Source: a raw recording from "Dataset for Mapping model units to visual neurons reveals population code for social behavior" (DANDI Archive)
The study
The authors ask how lobula columnar (LC) neurons, which carry visual signals from the fruit fly's optic lobe to the central brain, encode the sight of a female and guide male courtship. They combine courtship sessions with silenced LC types, a network model and calcium imaging.

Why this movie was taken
It is one of many recordings collected to measure the visual responses of five LC types (LC6, LC11, LC12, LC15, LC17). The file does not say which type this is. The male (4-7 days old) is head-fixed on an air-supported ball; a screen on his right shows moving spots and an animated female changing size, position and rotation. Stimulus times are not recorded. Filmed is an optic glomerulus in the right hemisphere, the massed axon terminals of one LC type, with GCaMP6f (brighter when calcium rises). Left: fluorescence. Right: smoothed rise above each pixel's 25th percentile in this clip, black to white. Single-plane two-photon; 200 frames over 59.7 s, 0.3 s apart, each averaging 15 raw frames; an excerpt of a longer session. Sideways motion corrected; depth motion and bleaching not. Scale and orientation unknown.

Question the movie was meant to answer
Does calcium in these terminals change during the session, and if so when, where and how strongly?

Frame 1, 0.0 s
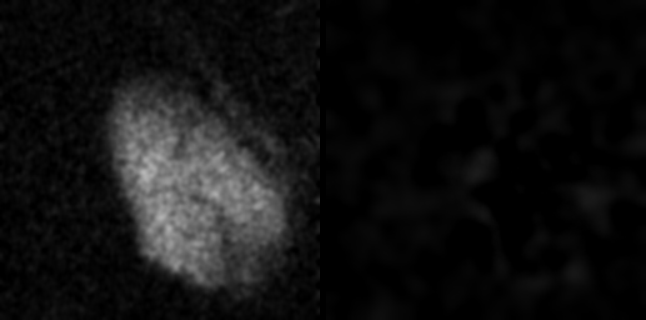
The axon terminals of one lobula columnar type are packed here into an optic glomerulus, a compact oval neuropil sharply set off from its nearly unlabelled surroundings. Known anatomy supplies the rest: each LC cell spreads dendrites over a small patch of the lobula, so the population tiles visual space, and all the axons converge on this one glomerulus, where much of the retinotopic order is lost in most types. When a suitable object, such as a moving spot or a female-sized shape, crosses their receptive fields, the cells depolarise, voltage-gated calcium channels open in the terminals, and the calcium entry drives transmitter release onto central neurons that can steer courtship. GCaMP6f reports that calcium, so it stands close to the output this male's brain receives.

At this moment the terminals are near rest. Resting GCaMP6f fluorescence fills the glomerulus, somewhat unevenly, probably because axon density and indicator level vary and unlabelled partners or glia occupy the darker gaps. The rise map is almost empty, with only faint patches that resemble those outside the neuropil and so are probably noise. "Rest" means close to each pixel's low level in this clip; it cannot exclude steady tonic calcium. Whether a stimulus is on screen is unknown.

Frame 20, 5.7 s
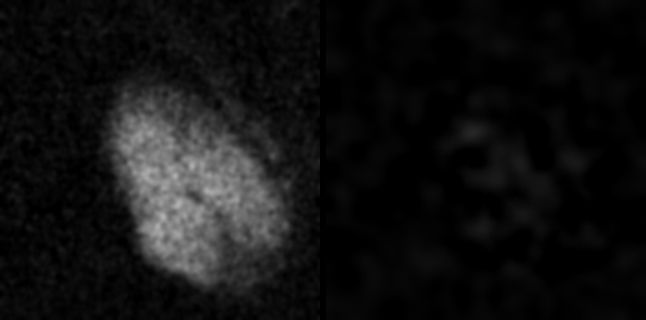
The terminals stay close to rest for these first six seconds, with no clear calcium response across the population. GCaMP6f fluorescence keeps roughly the same level throughout the glomerulus, and the isolated patches in the rise map change place from moment to moment, which supports reading them as noise. Either nothing on the screen is driving this LC type strongly, or whatever is shown recruits too few cells to stand out among the pooled terminals.

At 5.7 s the faint rises gather within the glomerulus more than before. They could be the start of a weak response, with a little calcium entering a subset of terminals, but they are barely above the earlier flicker and need to persist or grow. Slight depth movement is an alternative: the dark cleft between terminal fields and the faint strand alongside the glomerulus, possibly neurites, vary in sharpness, as if slightly different tissue enters the plane.

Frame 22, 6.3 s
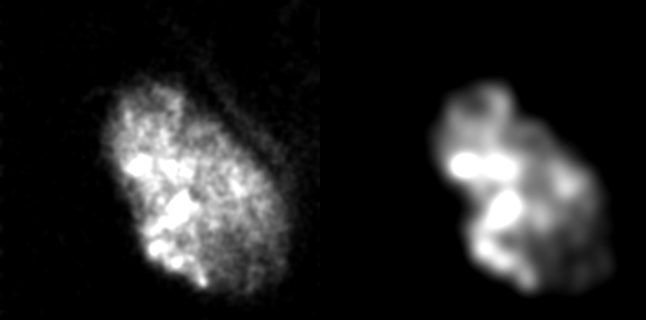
The terminals are now mounting a strong calcium response, the first in this clip, and something in the visual scene probably caused it. At 6.0 s GCaMP6f rises modestly in a patchy band through the glomerulus, and by 6.3 s almost all of the neuropil is up, with several clusters at the top of the display range, so their peak is hidden. The lower-edge and central clusters lead at 6.0 s; the brightest marginal cluster is less raised then and catches up, and the lower far flank responds least.

The faint background light outside the tissue begins to fall in the same frame as the calcium rise and is almost gone by 6.3 s. Recordings from other males in this dataset show similar dips, some without any calcium response, so the terminals do not cause them. They are probably stray light from the stimulus screen, which would mean that the screen has darkened or a large dark shape is growing on it. In LC6, one candidate type, a dark expanding disc drives the terminals strongly and plain darkening moderately (PMC5293491). Growth over two frames suggests that calcium entry is continuing and more terminals are being recruited, some axons harder than others. Depth movement alone is unlikely, since the outline and central gap persist.

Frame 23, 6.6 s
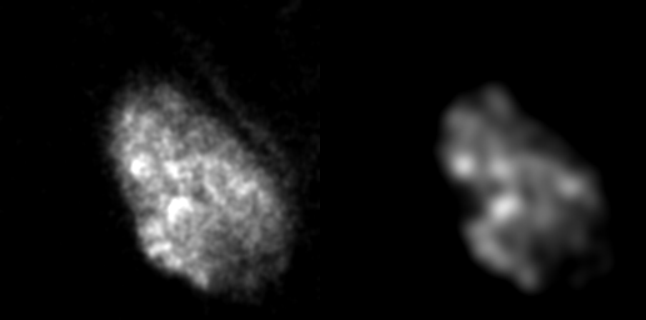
The terminals' calcium is already falling, so the response is a brief transient, cresting near 6.3 s rather than building to a plateau. GCaMP6f loses about a third of its rise within one frame, and the clusters that had reached the top of the range are now below it. The central and marginal clusters remain the brightest, the far-flank spot persists more dimly, and the lower edge has lost about half of its rise. The lower far flank again shows the least.

A fall this fast suggests that calcium entry slowed sharply soon after 6.3 s, leaving pumps and exchangers to clear the terminals. GCaMP6f takes a few tenths of a second to dim, so calcium itself probably fell sooner. The background light is still low, so the drop is not a response to its return; the drive may have ended because a dark shape stopped growing or moving, or because the LC cells adapted or were inhibited. The same hot spots persisting through the decline supports differently driven axons over depth movement.

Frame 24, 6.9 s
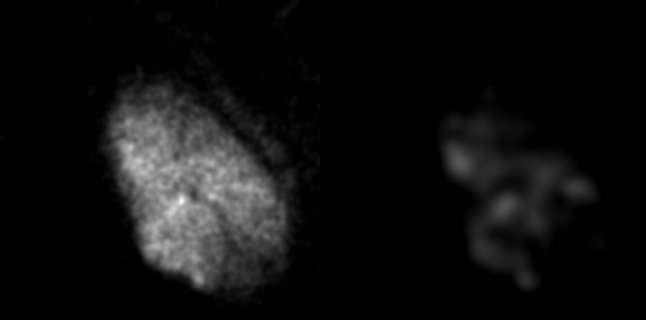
The terminals are clearing this transient quickly but are not yet back to rest 0.6 s after the crest. The GCaMP6f rise has halved again in one frame. Background light, which adds to every pixel, is still missing, so the glomerulus looks closer to rest than it is; allowing for that, about a third of the crest probably remains. A decline this steep is close to the indicator's own off-rate, so calcium entry has largely stopped, and pumps and exchangers are clearing what is left.

The leftover signal is uneven. The marginal and central clusters stand highest, with a weaker far-flank spot, probably because those terminals loaded most calcium, although slower clearance or weak continued drive would look similar. The bright cluster between the marginal and central ones has faded further than either, so its axons may have stopped firing sooner. The dark cleft is sharper, so a slight depth shift may contribute to these local differences. It would not readily explain such a widespread fall within an unchanged outline.

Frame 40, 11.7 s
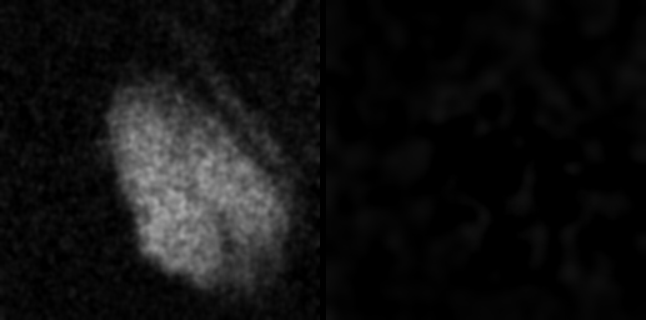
The terminals clear the transient more slowly than they first appeared to, and are at rest from about 8.7 s. The rise map looks almost empty by 7.8 s, but the background light is still missing then and hides part of the signal. When it returns at 8.1 s, a weak GCaMP6f rise is visible across much of the glomerulus, fades at 8.4 s and is gone by 8.7 s. Allowing for the lost background, calcium falls smoothly from about a third of the crest at 6.9 s to roughly an eighth at 7.8-8.1 s. This weak rise is therefore probably the tail of the first response, perhaps held up by weak continued drive while the scene stayed dark, although a small response to the returning light cannot be excluded.

The background stays low for about two seconds, so the large calcium response marks mainly the onset of the darkening rather than its whole length. That fits adaptation or inhibition, or cells that respond to a dark edge only while it moves or grows. From 8.7 to 11.7 s only noise-like patches remain. The cleft varies slightly in sharpness, which suggests small depth shifts rather than calcium changes.

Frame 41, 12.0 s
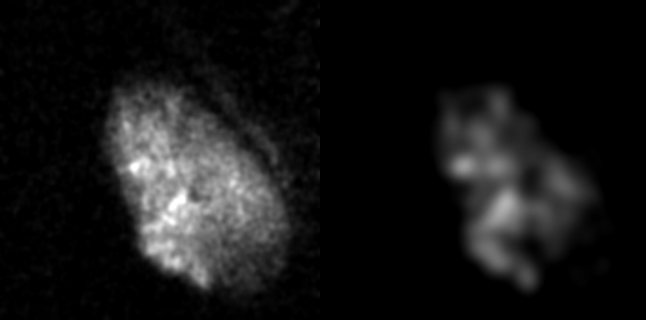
The terminals are responding again: within one 0.3 s frame, calcium has gone from rest to a clear rise across much of the glomerulus. GCaMP6f is highest in the central and marginal clusters, with the lower edge well up and a weaker rise along the far flank; the lower far flank again responds least. This broad pattern repeats the first transient, which supports the idea that some axons are consistently driven harder or load more calcium.

The background light outside the tissue drops in this same frame, as it did at the first onset 6.0 s ago and about 4 s after it last returned. Two responses, each tied to a dimming, make a repeated visual event much more likely than spontaneous activity, although the link to the screen remains an inference. The population has recovered enough to be driven strongly again, so any adaptation was not long-lasting. The cleft seen at 11.7 s has partly filled, so some depth shift is possible, though it would not readily produce such bright, recurring clusters.

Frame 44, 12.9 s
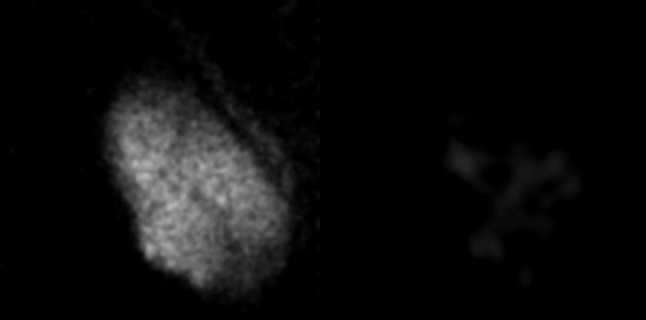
The terminals have gone through a second brief transient: calcium crests near 12.3 s and is well down, though not yet cleared, by 12.9 s. GCaMP6f keeps climbing after 12.0 s, mainly along the far flank and between the clusters. The background light is still falling in these frames and masks part of that climb; allowing for it, about two thirds of the rise was in place at 12.0 s. The signal then drops by nearly half in one frame, as after the first crest, so calcium entry again slows abruptly while the scene is still dim, and pumps and exchangers take over.

The central and marginal clusters lead again, but even at the crest they stay below the top of the display range and the whole-glomerulus rise is only about two thirds of the first. The drive may have been smaller or partly adapted, or the true peak may have fallen between frames. At 12.9 s the display shows only a faint remnant, but with the missing background restored about a third of this crest probably remains. The strand alongside the glomerulus has sharpened, so a small depth shift, as well as the darker background, may affect local detail.

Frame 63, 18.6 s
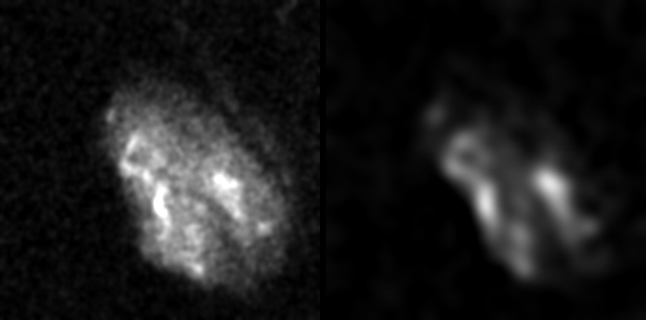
The terminals finish clearing the second transient by about 14.7 s, rest for several seconds, then respond a third time. A weak rise across the glomerulus shows at 14.1 s, when the background light returns, and fades within 0.6 s, just as after the first response; it is probably the last of the calcium tail. From 14.7 to 18.0 s only noise-level patches remain. At 18.3 s GCaMP6f rises first in a far-flank spot and a patchy band, and by 18.6 s it fills narrow, branching strands, probably individual terminals or small bundles: a chain along the margin, a strong streak across the cleft in the far-flank half, and a weaker one toward the lower edge.

The rise is about as widespread as at 12.0 s, but its peaks lie along different branches. Another object position, size or motion could drive a different subset of LC cells, or the plane may have shifted to cut different branches. This time the background light does not fall, so the drive is not another large darkening. The onset nevertheless comes about 6 s after the last and about 4 s after the light returned, as before, which strengthens the case for a stimulus schedule.

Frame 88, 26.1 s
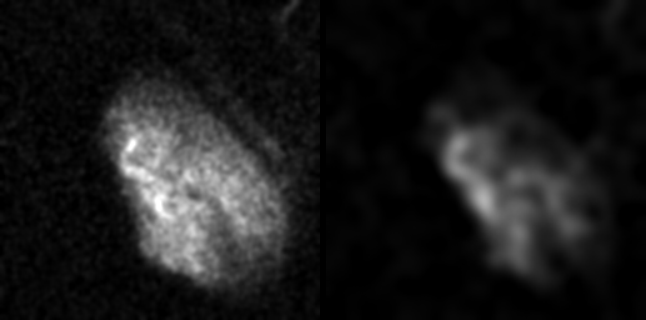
The terminals no longer give one brief transient and then clear: calcium stays raised without a return to rest from 18.3 s onward. GCaMP6f holds near its 18.6 s level until about 22.5 s, drops to less than half at 23.1 s, and then swings at a lower level, with a further dip at 25.5 s and a partial recovery by 26.1 s. Over the second half of this stretch the average rise is a little over half of that in the first. Continued drive, as from an object that remains in view and moves, is the likely cause, with some adaptation or weaker stimulation as it goes on.

The leading branches also change, but probably not mainly because drive passes from axon to axon. The marginal chain of 18.6 s gives way to an upper-centre strand, then to an upper-margin spot with a lower-edge cluster at 20.1-21.3 s, and then the same patterns return in reverse, reaching the chain again at 22.5-22.8 s. A curved neurite well outside the glomerulus appears around the chain pattern and disappears in between. That back-and-forth is what a plane moving up and down through the neuropil would show, perhaps as the male moves, so the plane is probably sampling different branches of a broadly active population.

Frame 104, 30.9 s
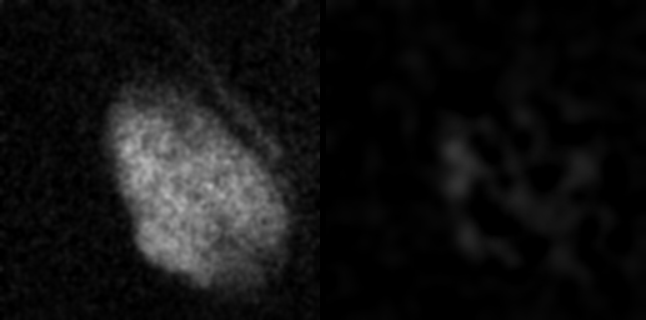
The terminals stay active through this stretch at a declining level, and reach their lowest point so far in the episode, though not full rest, by 30.9 s. The GCaMP6f rise swings up and down within a second or less, with maxima near 27.0, 27.9 and 29.1 s, each lower than the one before. At 30.9 s the population is still slightly above the level of the true pauses, by less than a tenth of the first crest. The drive is probably weakening or the LC cells adapting.

The apparent hand-over between branches continues as before. The marginal chain leads at 26.1 s, a narrow streak from the centre to the lower edge at 27.0-27.3 s, the chain again at 28.8 s, and the lower-edge streak at 29.7-30.3 s. The curved neurite outside the glomerulus reappears at 26.7, 27.9 and 29.1 s, between these patterns, so the plane is probably still moving in depth and part of each swing may be tissue entering and leaving it. A moving object handing drive from one group of LC cells to another remains possible, but this single plane cannot separate the two.

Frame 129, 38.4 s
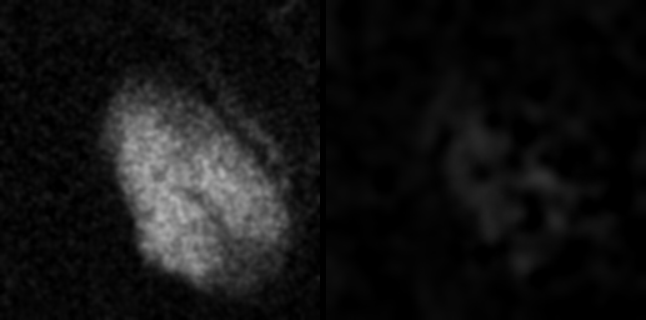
The terminals strengthen again before reaching rest, so the low point at 30.9 s was a dip within continuing activity. GCaMP6f climbs to about a third of the first crest by 32.7 s, when the marginal chain and the cleft-side streaks lead, and rises again near 34.5 and 36.3 s after dips at 33.3 and around 35.4 s. Smaller rises follow at 37.2 and 38.1 s. At 38.4 s the signal is low but still about a tenth of the first crest above rest. Renewed or repeated drive from something still in view is likely, and spontaneous activity less so, because the population stays raised for so long after being silent before 18 s.

The same small set of patterns keeps coming back: the chain at 32.7 s, an upper-margin spot with a lower-edge cluster at 34.5-34.8 s, a strand and far-flank spot at 35.7 s, and the chain again at 36.3 s. The curved neurite outside the glomerulus shows at 32.4, 33.9, 36.0 and 38.1 s, as the patterns change, so depth movement probably still selects which branches are seen. The same axons may therefore be active throughout, and a local fading need not mean that their drive stopped.

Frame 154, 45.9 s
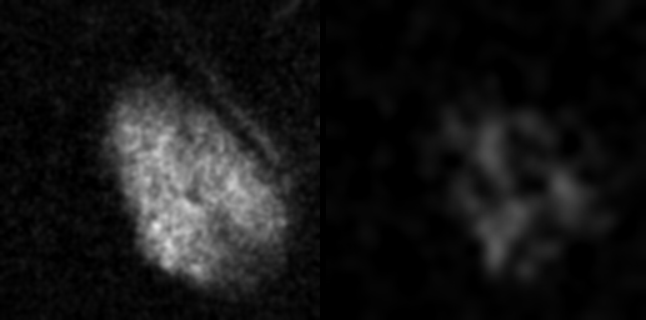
The terminals remain weakly and unsteadily active, closest to rest near 41 s. Calcium rises to about a quarter of the first crest by 39.3 s and holds until 40.2 s. It then falls by 41.1 s to about a twentieth, the lowest level since 18.3 s, and climbs again to a moderate peak at 42.9 s and another at 44.4-44.7 s. At 45.9 s GCaMP6f is rising once more. Drive to the LC cells is thus probably intermittent or varies with the object's position and size, with adaptation keeping the responses below those at 19-22 s.

The marginal chain leads at 39.0 and 42.9 s, the upper-centre strand with the far flank at 39.9 and 45.9 s, and a curved streak from the lower edge toward the centre at 44.7 s, with an upper-margin cluster. All of these sites led earlier in the episode. Their recurrence suggests that the same branches stay available to be driven, while small depth movements, visible in the changing cleft and in the neurite outside, probably decide which ones are in the plane. The overall fall at 40.8-41.1 s, seen across the whole glomerulus, is harder to explain by depth and is probably a real lull.

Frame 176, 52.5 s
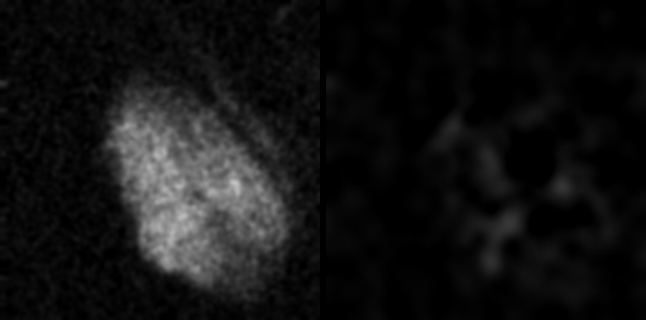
The terminals give a last few moderate rises and then fall silent, ending an episode of about 30 s. Calcium peaks at 46.2 s at roughly a third of the first crest, dips at 46.8 s, and rises again at 47.1-47.4 s through the marginal half and down to the lower edge. It is still moderate at 48.3 s, drops by about two thirds in the next frame, and reaches rest by 49.2 s. So widespread an ending suggests that the drive itself stopped, probably because the object left the screen, leaving pumps and exchangers to clear the terminals. From 49.2 to 52.2 s there is no response, which confirms how different the weak activity near 31, 38 and 41 s was from true rest.

At 52.5 s faint rises reappear in the lower-edge streak, the upper-centre strand and the far flank, about 4 s after the episode ended. That gap matches the pauses between each return of the background light and the next response, so another stimulus may be starting. The cleft has also sharpened after looking blurred during the quiet, so a return to a similar depth could produce part of this weak pattern.

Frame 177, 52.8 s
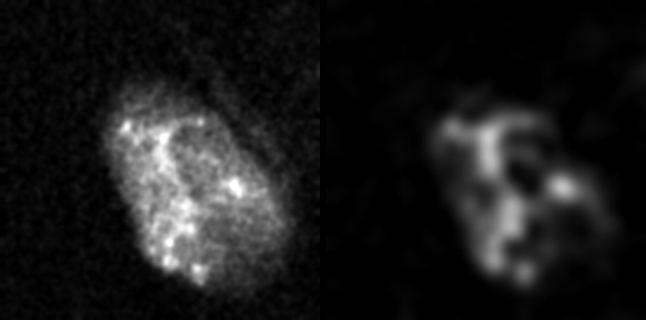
The terminals now respond abruptly: within 0.3 s calcium rises steeply in a sharply defined, branching subset of axons. GCaMP6f is highest in the upper-centre strand, the lower-edge streak and a compact far-flank spot, precisely the sites that were faintly raised at 52.5 s. That earlier pattern was therefore probably the start of calcium entry rather than mainly a return to a similar depth. The upper marginal cluster, an arch across the upper end and a second lower-edge spot have joined, while the lower far flank stays near rest.

The background light outside the tissue begins to fall in this frame, as it did at the first two onsets, so a common visual drive, probably a darkening or a growing dark shape, has most likely reached many LC cells together. The faint rise one frame earlier may reflect a dark shape still too small to change the background. The strands are probably heavily loaded branches or small bundles, with less active axons between them. Their pattern resembles one seen repeatedly during the long episode, so the choice of branches may partly reflect the plane, but depth shift would hardly make so many known sites brighten together within a similar outline.

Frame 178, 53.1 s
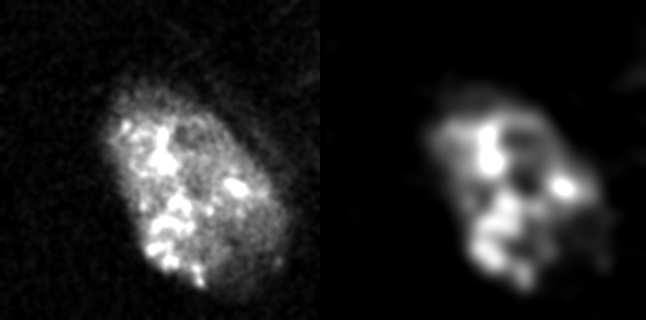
The terminals are still loading calcium, and the response is growing mostly by intensifying in axons already active at 52.8 s. The GCaMP6f rise in the upper-centre strand and far-flank spot now reaches the top of the display range, so local peaks are hidden, as in the first crest. Averaged over the glomerulus, however, this response is somewhat weaker, at about three quarters of the first, probably because fewer of the axons between the strands are loaded. The lower-edge streak brightens almost as much and broadens toward the margin, while a weaker patch appears between it and the far-flank spot, so neighbouring terminals have probably joined.

The upper marginal cluster and the arch gain less, so drive there is probably weaker or already levelling off. The lower far flank remains near rest. The background light is still falling, but more gradually and less far than in the first two events, as a smaller or slower dark shape might cause. Continued firing in strongly driven LC cells would explain the growth, although the indicator's own lag could contribute. A small depth shift may reshape individual branches, but separated sites brightening together around the same dark gaps favours real calcium entry.

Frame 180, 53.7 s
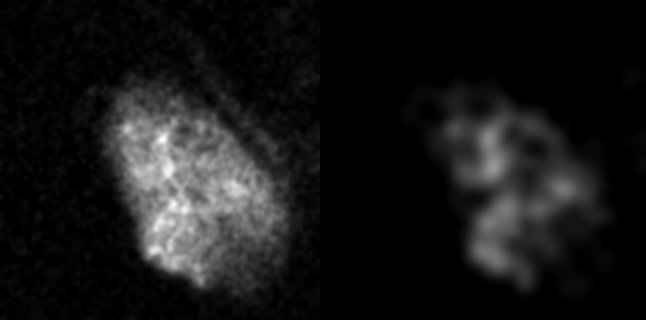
The terminals hold their calcium high for one more frame, then the response collapses across nearly all active axons at once. At 53.4 s the upper-centre strand's lower end and the far-flank spot are still near the top of the display range. The inner end of the lower-edge streak has brightened and a small spot toward the margin has joined, while the arch, the upper end of the strand and the streak's foot are already dimming. Drive was thus probably still reaching some LC cells as it left others, although a slight depth shift could contribute.

By 53.7 s the GCaMP6f rise has dropped by about half at the strongest sites, leaving a dim copy of the same pattern. Such a shared fall suggests that calcium entry largely stopped together and clearance took over, as after the first two transients. The background light stopped falling at 53.4 s and stays low and steady at 53.7 s. The collapse therefore comes while the scene is apparently still dimmed but no longer changing, which fits LC cells that respond to the change itself. Adaptation or inhibition within the circuit could produce the same timing.

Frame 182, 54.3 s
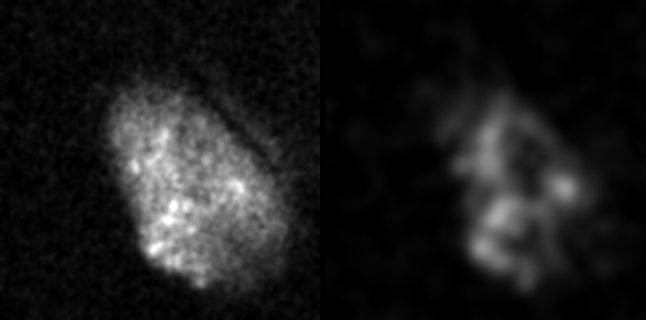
The terminals clear most of their remaining calcium by 54.0 s, then load it again one frame later, just as the background light returns. At 54.0 s GCaMP6f leaves only a dim trace of the earlier pattern. By 54.3 s the far-flank spot and both ends of the lower-edge streak are brighter than at 53.7 s, and the upper-centre strand has recovered to about its level then, so the population is back to roughly half of the 53.1 s peak. The returning light itself adds only a small part of this rise.

Largely the same axons are re-engaged, so the likeliest reading is that these LC cells respond both when part of the scene darkens and when the dark shape disappears. The match is not complete: the upper marginal cluster stays dim, while a small spot beside the strand, on the margin, stands out. Terminals that reload this quickly cannot be deeply adapted; drive probably paused while the scene was steady. Rebound after release from inhibition could give the same timing. Depth shift may contribute to local detail, because the texture is blurred at 54.0 s and crisp at 54.3 s while the strand outside fades.

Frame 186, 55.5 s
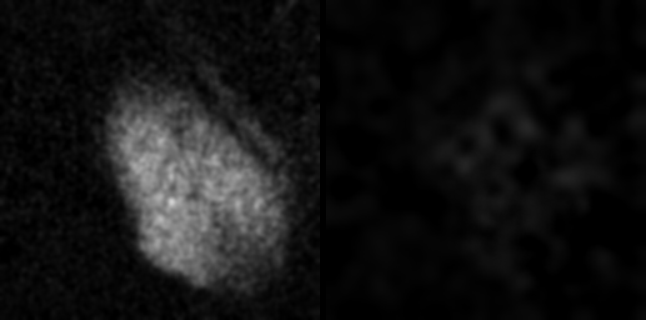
The terminals hold the second burst for one more frame and then clear it, so the population is close to rest by 55.5 s. At 54.6 s GCaMP6f stays about as high as at 54.3 s overall, but the balance shifts. The small marginal spot and the patch linking the inner end of the lower-edge streak to the far flank brighten, while the streak's foot dims slightly. Some LC cells were thus probably still gaining drive as others lost it.

The rise then falls by roughly half at most sites by 54.9 s, and further at the far-flank spot, whose axons may have stopped firing sooner. By 55.2 s only the streak's inner end, its neighbouring patch and the marginal spot stand out faintly, and by 55.5 s the remnants are near noise. Such a steady decay fits calcium clearance after entry has largely stopped. The flank difference could partly be depth shift, since fine texture also blurs, but the overall loss within the same outline is hard to explain that way.

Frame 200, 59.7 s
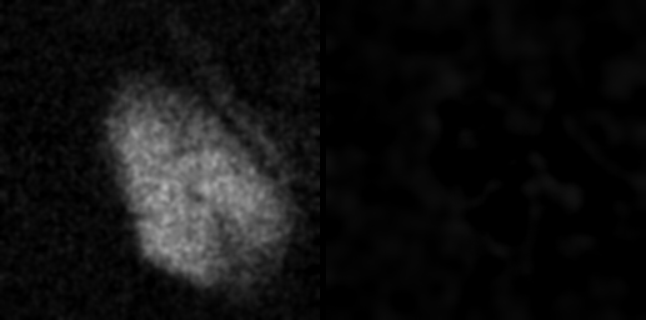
The terminals finish clearing the second burst by about 56.1 s and then stay at rest to the end of the clip. Only weak GCaMP6f patches remain, and they change place between frames and include areas outside the neuropil, so they are probably noise. With no afteractivity in the axons that led at 53 s, their drive has probably ended. Resting fluorescence is the same as in the earlier pauses, so bleaching over the minute is small.

The central gap and cleft open and blur slightly between 55.5 and 59.7 s, yet no bright clusters appear. Small depth shifts alone therefore do not create strong responses in resting tissue. They can still change which branches are seen when the population is active.

Over the minute, this LC population gave two brief, broad transients at the onset of background dimmings, then about 30 s of uneven, weakening activity without such a dimming, and finally a strong double burst at the start and end of a partial dimming. The stray light makes visual drive the likely cause, though what was on the screen is not recorded.

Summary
Each LC cell views a small patch of the visual scene, and the axons of one type converge in this optic glomerulus. When the cells are driven, calcium enters their terminals and triggers transmitter release onto central neurons; GCaMP6f reports that calcium. The terminals were near rest until 5.7 s, then gave a broad, brief transient that crested near 6.3 s, had fallen to about a third by 6.9 s and was gone by 8.7 s. A weaker one began at 12.0 s, crested at 12.3 s and cleared by 14.7 s. From 18.3 to 48.3 s the population stayed active without returning to rest, strongest until 22.5 s and weaker and fluctuating afterwards. After a pause of about 4 s, a strong branching response began faintly at 52.5 s, peaked at 53.1-53.4 s, collapsed by 53.7 s and was followed by a weaker burst at 54.3-54.6 s. The population was at rest from about 56 s. Background light outside the tissue, probably stray light from the screen, was low at about 6.0-7.8, 12.0-13.8 and 52.8-54.0 s. Visual drive is therefore much more likely than spontaneous activity.

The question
The movie answers this well for when, and partly for where and how strongly. Terminal calcium clearly changes, with strong responses at 6.3, 12.3 and 53.1 s, one long weaker episode, and true rest before, between and after. The first two responses cover most of the glomerulus; the last is concentrated in a central strand, a lower-edge streak and a far-flank spot. Averaged over the glomerulus, the 12.3 s response is about two thirds of the first and the 53.1 s response about three quarters. These are estimates, because the brightest pixels saturate and the missing background light hides part of the signal during the dimmings. During the long episode depth movement probably changes which branches are in view, so the movie cannot say which axons were active when. The stimulus identity and the cell type remain unknown.

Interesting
First, the large responses start with a dimming but fade while it lasts about two seconds. The cells may signal a dark shape growing or moving rather than darkness itself. In LC6 a dark looming disc drives the terminals more than matched darkening does (PMC5293491). I am confident of the timing, less so that the light comes from the screen. Logged stimuli with expanding discs and matched dimming would test it.

Second, the double burst brackets a partial dimming: calcium rises as the light falls, collapses while it is steady, and rises again in largely the same axons at 54.3 s as it returns. Another male in the dataset does the same around a similar dip. Responses to both the appearance and disappearance of a dark shape, or rebound from inhibition, could explain this. Blocking inhibitory receptors and separating the two light steps would distinguish them.

Third, from 18.3 to 48.3 s a few spatial patterns recur in an orderly back-and-forth sequence, together with changes in tissue outside the glomerulus. This looks more like the plane moving through branches than drive passing between axons, and most LC glomeruli show little detectable retinotopy (PMC5293491, PMC7744102). Confidence is moderate. Volumetric imaging with a calcium-insensitive marker would settle it.

